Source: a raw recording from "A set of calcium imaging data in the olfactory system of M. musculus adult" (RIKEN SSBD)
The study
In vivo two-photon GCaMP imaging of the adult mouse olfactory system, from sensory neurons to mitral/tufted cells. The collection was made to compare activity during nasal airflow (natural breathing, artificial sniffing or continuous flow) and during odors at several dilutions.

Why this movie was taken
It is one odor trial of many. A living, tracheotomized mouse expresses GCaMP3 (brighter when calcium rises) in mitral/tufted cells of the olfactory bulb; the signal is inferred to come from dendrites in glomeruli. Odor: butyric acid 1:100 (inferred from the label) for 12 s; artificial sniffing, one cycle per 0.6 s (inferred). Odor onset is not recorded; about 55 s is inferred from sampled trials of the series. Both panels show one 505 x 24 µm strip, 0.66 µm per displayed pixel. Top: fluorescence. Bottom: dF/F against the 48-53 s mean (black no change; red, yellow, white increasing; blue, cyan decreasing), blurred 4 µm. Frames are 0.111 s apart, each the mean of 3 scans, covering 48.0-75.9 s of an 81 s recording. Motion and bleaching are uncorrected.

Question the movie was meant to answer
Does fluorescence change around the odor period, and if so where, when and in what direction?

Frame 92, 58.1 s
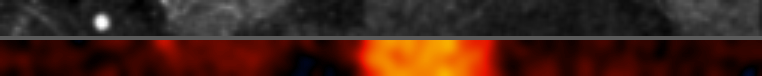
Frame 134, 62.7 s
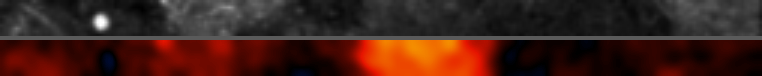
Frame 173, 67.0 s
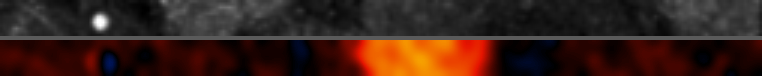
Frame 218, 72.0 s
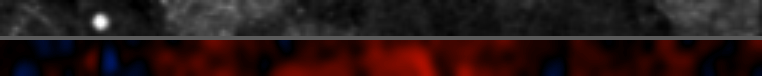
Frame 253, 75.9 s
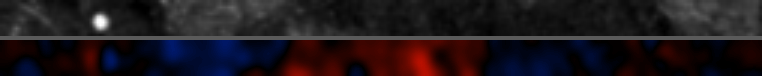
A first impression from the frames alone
Off-response that follows a neurite. Seen: at 67.9-68.7 s this region, almost flat during odor, brightens. At 68.7 s the dF/F forms an oblique streak aligned with the thin process in the fluorescence panel, which also looks clearer; it is gone by 69.5-70.3 s. Notes: about 13%, and seen in other trials. Inference: this may be an offset response of an individual dendrite or fibre rather than a whole glomerulus, driven by post-inhibitory rebound or release from lateral inhibition. Small movement could mimic signal along a thin process, but the soma does not jump then and the signal spreads beyond the line.

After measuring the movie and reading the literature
One thin nerve fibre lights up after odor
In 4 of 4 trials of one odor in one imaged spot, a thin nerve process in the mouse smell centre brightened for about a second just after the odor stopped, more than the tissue around it; sideways motion does not explain this, but its cause was not tested.

The tests that would settle the cause (a blank-valve trial, varied odor durations, GABA receptor block, tracing the fibre) could not be run. What follows concerns one fibre in one field, seen in 4 of 4 trials of one odor.

When butyric acid ends, a thin process at the left end of the strip brightens. During odor it is +11 to +20% above baseline, no more than its surroundings; just after, it reaches +33 to +54% for a little over a second. In every trial the largest step in the record starts at 67.4-67.9 s, at least 2.7 times any step elsewhere. It crosses threshold about one sniff cycle after the last odor-driven peak of the central glomerulus.

The rise is strongest on the fibre: none of 52 same-slope lines elsewhere matches it in any trial. It is not exclusive. Tissue at least 15 pixels away also rises by 3 to 9 points in 4 of 4 trials, and the independent dF/F panel shows the flanks brightening less than the fibre.

Lateral motion reproduces at most 4% of the effect, although the signal correlates with sideways shift within the odor, up to r = 0.69 in this trial. Fibre width and tissue texture show no refocusing at offset; depth itself was not measured. Averaging three scans cannot create a second-long rise. Clipping and saturation are negligible on the fibre. The unknown black level inflates the percentages, and a single plane cannot tell one dendrite from a tight bundle or show its cell.

The best explanation, at about 60%, is calcium entry on release from odor-evoked inhibition. A raw dip at odor onset in 3 of 4 trials (mean -2.9%, while background rose) fits weakly; the window was chosen after the fact, and no dimming lasts through the odor. A valve-closure airflow transient (15%) is the main rival, followed by a broader local off response (12%).

OFF responses are already known. The nearest paper opened, PMC13066794, reports them in mitral/tufted glomerular dendrites and suggests release from inhibition; PMC3578271 shows them in juxtaglomerular cells, and PMC6397952 shows decrement-sensitive spiking. What remains new is the single-process scale under inferred artificial sniffing. The source paper was not read, so whether it plots this is unknown.

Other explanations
Exclusive with the best explanation; probabilities sum to 1.
1. Airflow or pressure transient at valve closure acting on airflow-sensitive input, 15%. For: locked to offset, no blank trial. Against: no matching rise at odor onset in 4 of 4 trials; the signal outlasts the transient expected of a valve. Neither excludes it.
2. Local off activity of many processes, this fibre only the brightest, 12%. For: far background and panel flanks rise in 4 of 4; neuropil to the left rises in 4 of 4 (32 to 41, 23 to 38, 19 to 21, 5 to 10%). Against: neurite rise is several times larger.
3. Other neural drive (late input, odor washout, off-responding sensory neurons), 7%. Against: the off level exceeds the odor level 2.7-fold or more in raw signal in 4 of 4 trials.
4. Axial movement, 4%. For: one plane only; in trial 10 one frame near 67.4 s shows a soma jump. Against: that frame precedes the 67.6-69 s window; width and texture stable in 4 of 4.
5. Lateral movement or scattered light, 2%. For: in-odor correlation with x shift. Against: synthetic motion gives at most 4% of the effect; the large glomerulus falls as the fibre rises.

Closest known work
Nearest: PMC13066794 (opened at matching passages): mitral/tufted glomerular dendrites show OFF activation after odor, with release from inhibition proposed. Same: dendritic calcium rise after odor. Different: whole glomeruli, GCaMP6f, 5 s odors. Left as new: one resolvable process, timed against inferred artificial sniff cycles.
PMC3578271 (opened at passages): OFF transients in juxtaglomerular cells, 3% of responding cells and 2% of responding glomerular regions; varied durations proved offset locking. Different: bulk dyes, somata.
PMC6397952 (opened at passages): mitral/tufted spiking to concentration decrements within a sniff. Different: electrophysiology.
PMC3610170 (opened at passages): warns that sniff bursts at odor offset give apparent responses; less likely under artificial sniffing (inferred).
PMC4219419 (opened at passages): no neurite OFF response in those passages. PMC11908152 (opened): no match for the offset terms.

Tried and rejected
A straight-line region lay several pixels off the fibre; with it, 4 and 5 null lines exceeded the neurite in trials 8 and 10. With the traced ridge, 0 of 52 do.

A decline over trials was dropped as a claim: smoothed peaks fall (1.05, 0.89, 0.61, 0.55) but mean responses do not fall from trial 6 to 7 (+53, +54%), and repetition, bleaching and depth cannot be separated.

Propagation along the fibre: peak times in thirds are inconsistent. Link to the bright soma: its signal stays within 2% in 4 of 4 and no connection is visible, so it was not accepted. A mean rise of the left glomerulus: not seen, (26 to 22, 16 to 20, 22 to 20, 13 to 11%), although parts look brighter in maps.

A check failed on a formatting error and was rerun as a check. All ten searches were used.

